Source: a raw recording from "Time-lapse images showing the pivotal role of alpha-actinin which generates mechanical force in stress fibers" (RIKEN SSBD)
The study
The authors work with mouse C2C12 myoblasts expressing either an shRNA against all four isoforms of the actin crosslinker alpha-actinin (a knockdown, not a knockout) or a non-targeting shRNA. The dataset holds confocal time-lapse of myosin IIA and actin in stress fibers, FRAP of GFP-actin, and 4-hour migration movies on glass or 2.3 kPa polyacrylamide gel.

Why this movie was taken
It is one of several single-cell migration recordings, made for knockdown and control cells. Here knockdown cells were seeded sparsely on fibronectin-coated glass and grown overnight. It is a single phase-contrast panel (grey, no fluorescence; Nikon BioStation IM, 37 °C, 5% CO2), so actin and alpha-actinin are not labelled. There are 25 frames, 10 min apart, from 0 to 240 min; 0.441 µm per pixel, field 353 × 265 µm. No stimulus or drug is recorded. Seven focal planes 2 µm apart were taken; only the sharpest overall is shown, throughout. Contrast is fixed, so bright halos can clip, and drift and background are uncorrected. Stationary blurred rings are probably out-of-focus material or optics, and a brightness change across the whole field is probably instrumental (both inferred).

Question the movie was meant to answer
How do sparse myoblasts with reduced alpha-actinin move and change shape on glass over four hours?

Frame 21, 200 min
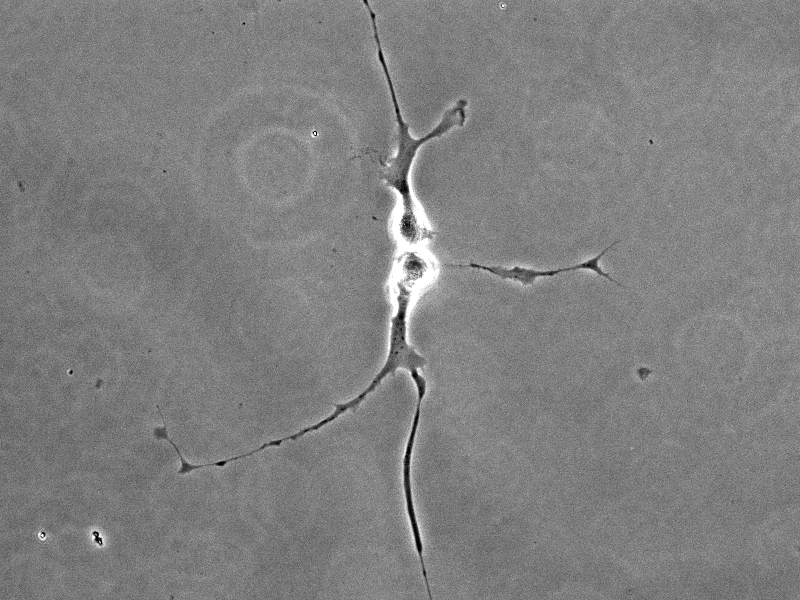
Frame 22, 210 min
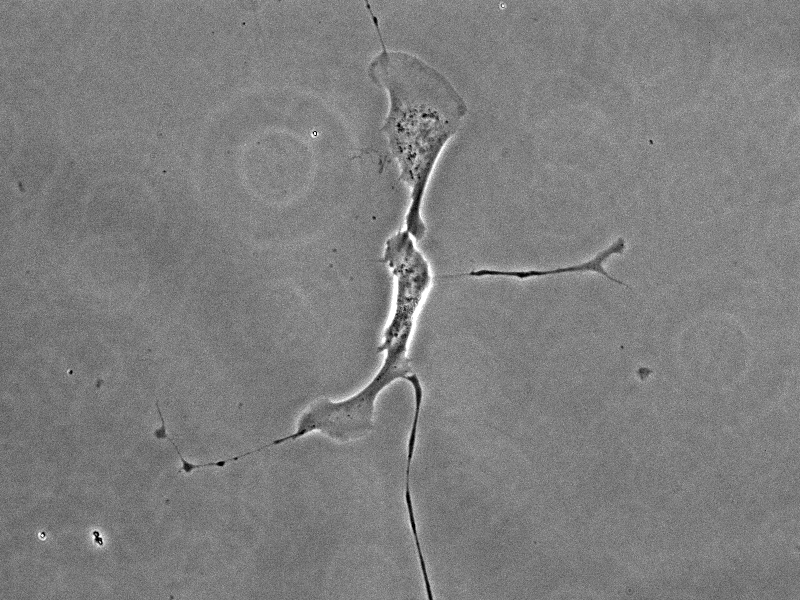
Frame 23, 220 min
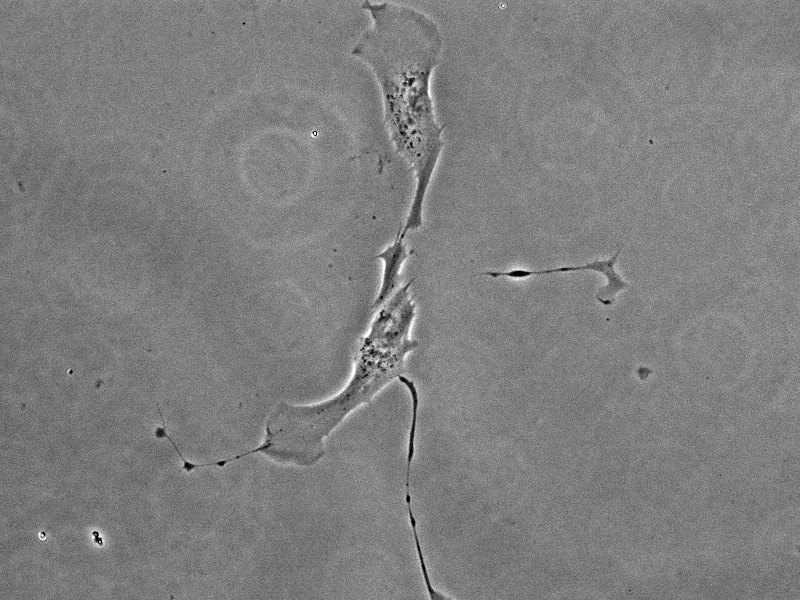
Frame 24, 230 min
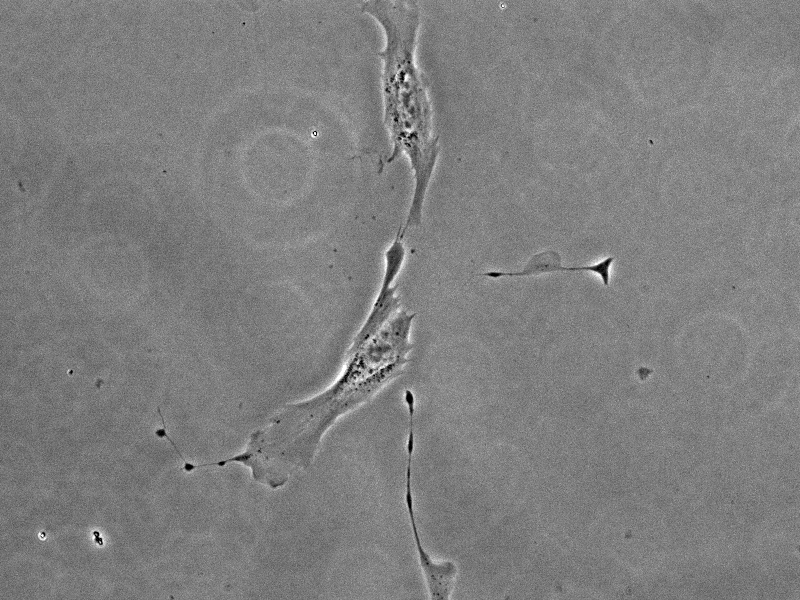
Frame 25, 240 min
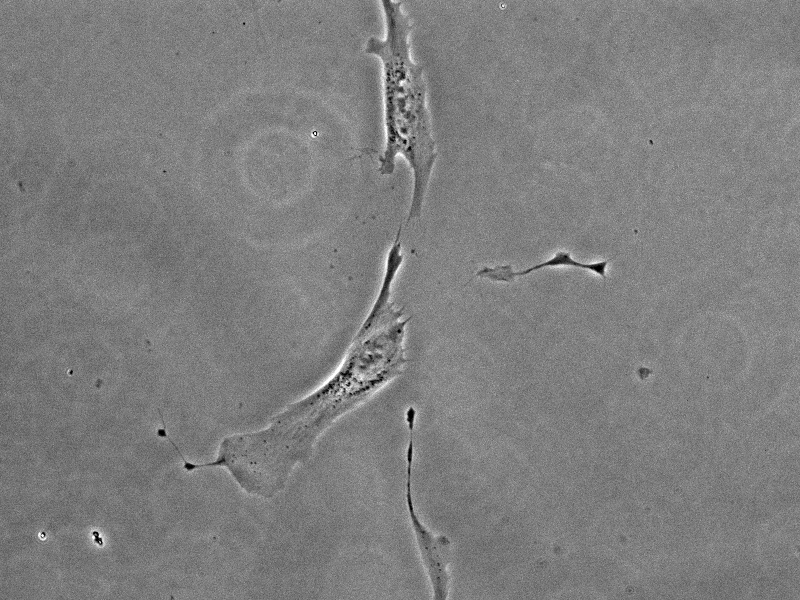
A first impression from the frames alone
One protrusive zone may shuttle along the stranded, nucleus-free arm. The notes describe fronts switching, but their order looks like travel. The flat lamella sits mid-arm at 200 min and at the outer tip at 210–220, then back mid-arm at 230 and at the inner end at 240, moving roughly 20–45 µm per step. The site just vacated usually collapses to a dense cord or knot. The neighbour's process also carries a swelling along its length. Inference: a thin fragment may support one travelling actin-rich patch that turns back at its ends, much like the growth-cone-like waves known in neurons, rather than independent competing fronts. Five frames 10 min apart cannot exclude separate random lamellae.

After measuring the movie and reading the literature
Flat lamella alternates along a stranded, nucleus-free arm
After a muscle precursor cell divides, one arm it leaves behind spreads a thin sheet at one place after another (middle, tip, middle, inner end), but five pictures ten minutes apart fit chance as well as travel, and neither of two other cut-off fragments did it.

The travel claim did not pass the tests that could be run. In this arm the order of the five lamella positions is no more path-like than a third of all possible orders (p=0.33), and of three severed fragments scored only this one spreads a flat sheet; a control and a knockdown fragment show dense knots that move and merge. Volume transfer could not be measured: phase darkness is not mass and its total wanders between 26k and 36k.

What is seen is real. When the knockdown myoblast divides, its right-hand arm stays on the glass, tethered by a thin thread until 210 min and with no visible thread from 220 min. A spread zone lies mid-arm at 200 min, the tip broadens at 210 (weakly) and carries a clear lamella at 220, a pale dome lies mid-arm at 230, and a lamella covers the inner end at 240. Steps are about 44, 1, 30 and 22 um. The site just left becomes a dense cord or triangle in 3 of 3 departures. But the inner lamella forms where a bead already sat, dense material stays at the tip and mid site, and the outward half happened before the arm was visibly cut. In-place spreading of separate swellings fits slightly better than a shuttle.

Attached arms are suggestive. Three show base-to-tip sequences of sheets: one control arm (four sequences, for example about 42, 68, 92, 118 um over frames 9-12), one knockdown arm and the neighbour's process. These arms were picked because they showed sheets, positions were read by eye, and no chance test was run. The record also holds contrary stretches: the control sheet stays or drifts inward at frames 7-9, several sheets coexist, the knockdown arm shows only knots from frame 19, another knockdown arm shows only knots at frames 13-25, and the present arm made no clear run while attached.

The apparent 2-3 um/min and flared shape resemble neuronal actin waves, and fins on 3T3 protrusions are cited in PMC5372798, the nearest opened paper. So outward waves, if that is what these are, are a known kind; only an inward return in a nucleus-free arm would be new.

Ten-minute sampling could itself turn separate sheets into apparent travel. Single-plane display could hide lifting but could not create sheets tens of micrometres apart. Actin, mechanism and any knockdown effect are untested. The source paper could not be read; the record and the review passages do not mention this. Verdict: sequence confirmed, travel undecided, whole round trip about 0.15, and about 0.12 for the full novel reading. Imaging LifeAct and a volume dye every 10-30 s would settle it.

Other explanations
1. Independent, in-place spreading and collapse of neighbouring varicosities (about 0.55). For: the inner lamella at frame 25 forms where a bead sat at frame 24; the frame 21 sheet forms on frame 20 beads; dense material stays at vacated sites; order compatible with chance, p=0.33. Against: ordered sequences in 3 attached arms, themselves not tested against chance.
2. Two separate waves rather than one reflected (about 0.25, within the wave reading). For: in the control arm a mid-arm sheet (78 um, frame 13) follows a tip sheet (118 um, frame 12), and frames 23-25 look inward (about 87, 65, then a side lamella nearer the base), with no need for a turn at an end. Against: no intermediate frames.
3. Recoil and re-spreading of an arm pulled off after division. Explains shortening and knots; does not by itself explain the pale dome.
4. Sampling: 10 min excerpting turns separate sheets into apparent travel. Not excluded; it is the main limit and the practical form of rival 1.
5. Focus, drift or display (below 0.03): one plane is shown throughout in this file, nearby cords stay sharp, and 20-45 um shifts far exceed visible drift. A single plane could hide raised material, so "collapse" may include lifting.
6. Knockdown-specific effect: not tested; sequences of similar look occur in 1 control arm.

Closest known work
Nearest opened: PMC5372798 (passages), on neuronal actin waves; it states that fin-like propagative structures similar to them were seen in 3T3 cells on nanofibres with neurite-like protrusions (Guetta-Terrier et al. 2015, not opened). Same: lamellar fins on thin protrusions of non-neuronal cells. Differs: nanofibres and intact cells; here flat glass, myoblasts, and one severed arm.
PMC5741660 (opened, passages): actin waves are growth-cone-like, 2-3 um/min, 2-3 per hour, mainly anterograde; the tip retracts before the wave merges. Similar look and apparent speed in the attached control arm. Differs: neurons, actin imaged.
PMC4805541 (opened, passages): waves from cell body to tip, shaft widening with measured volume increase. Here volume was not measurable.
PMC3914813 (abstract only): lamellipodia that appear and retract, and protrusions travelling along the cell edge; a precedent for either reading.
PMC4552846 (abstract only): anucleate Dictyostelium and leukocyte fragments bleb, so protrusion without a nucleus is not new.
PMC11347286 (opened, passages): same cell system, nothing on waves in those passages.
Left as new: only a possible inward return in a nucleus-free myoblast arm, 1 of 3 fragments, not distinguished from chance.

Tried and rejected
Tests the claim needs: (a) order against chance in this arm: run, p=0.33, not supportive; (b) repeat in other severed fragments: run, 0 of 2; (c) volume moving between sites: attempted, invalid, because integrated phase darkness totals vary between 26k and 36k and include halos and off-arm structures; (d) chance test on attached-arm sequences: not run, call budget used up; (e) fast actin imaging, drugs and laser-cut controls: cannot be run on these data.
Failed methods: a check returned nothing. Dark-pixel segmentation missed pale lamellae, so its areas and widths are not used. The first kymograph failed for the control arm (per-frame threshold). Straightened strips are usable by eye; the automatic width there also picks up tip ruffles and neighbouring material. Debris-centroid drift was too noisy to quote. Searches for severed-axon waves and 1D shuttling gave no direct match.

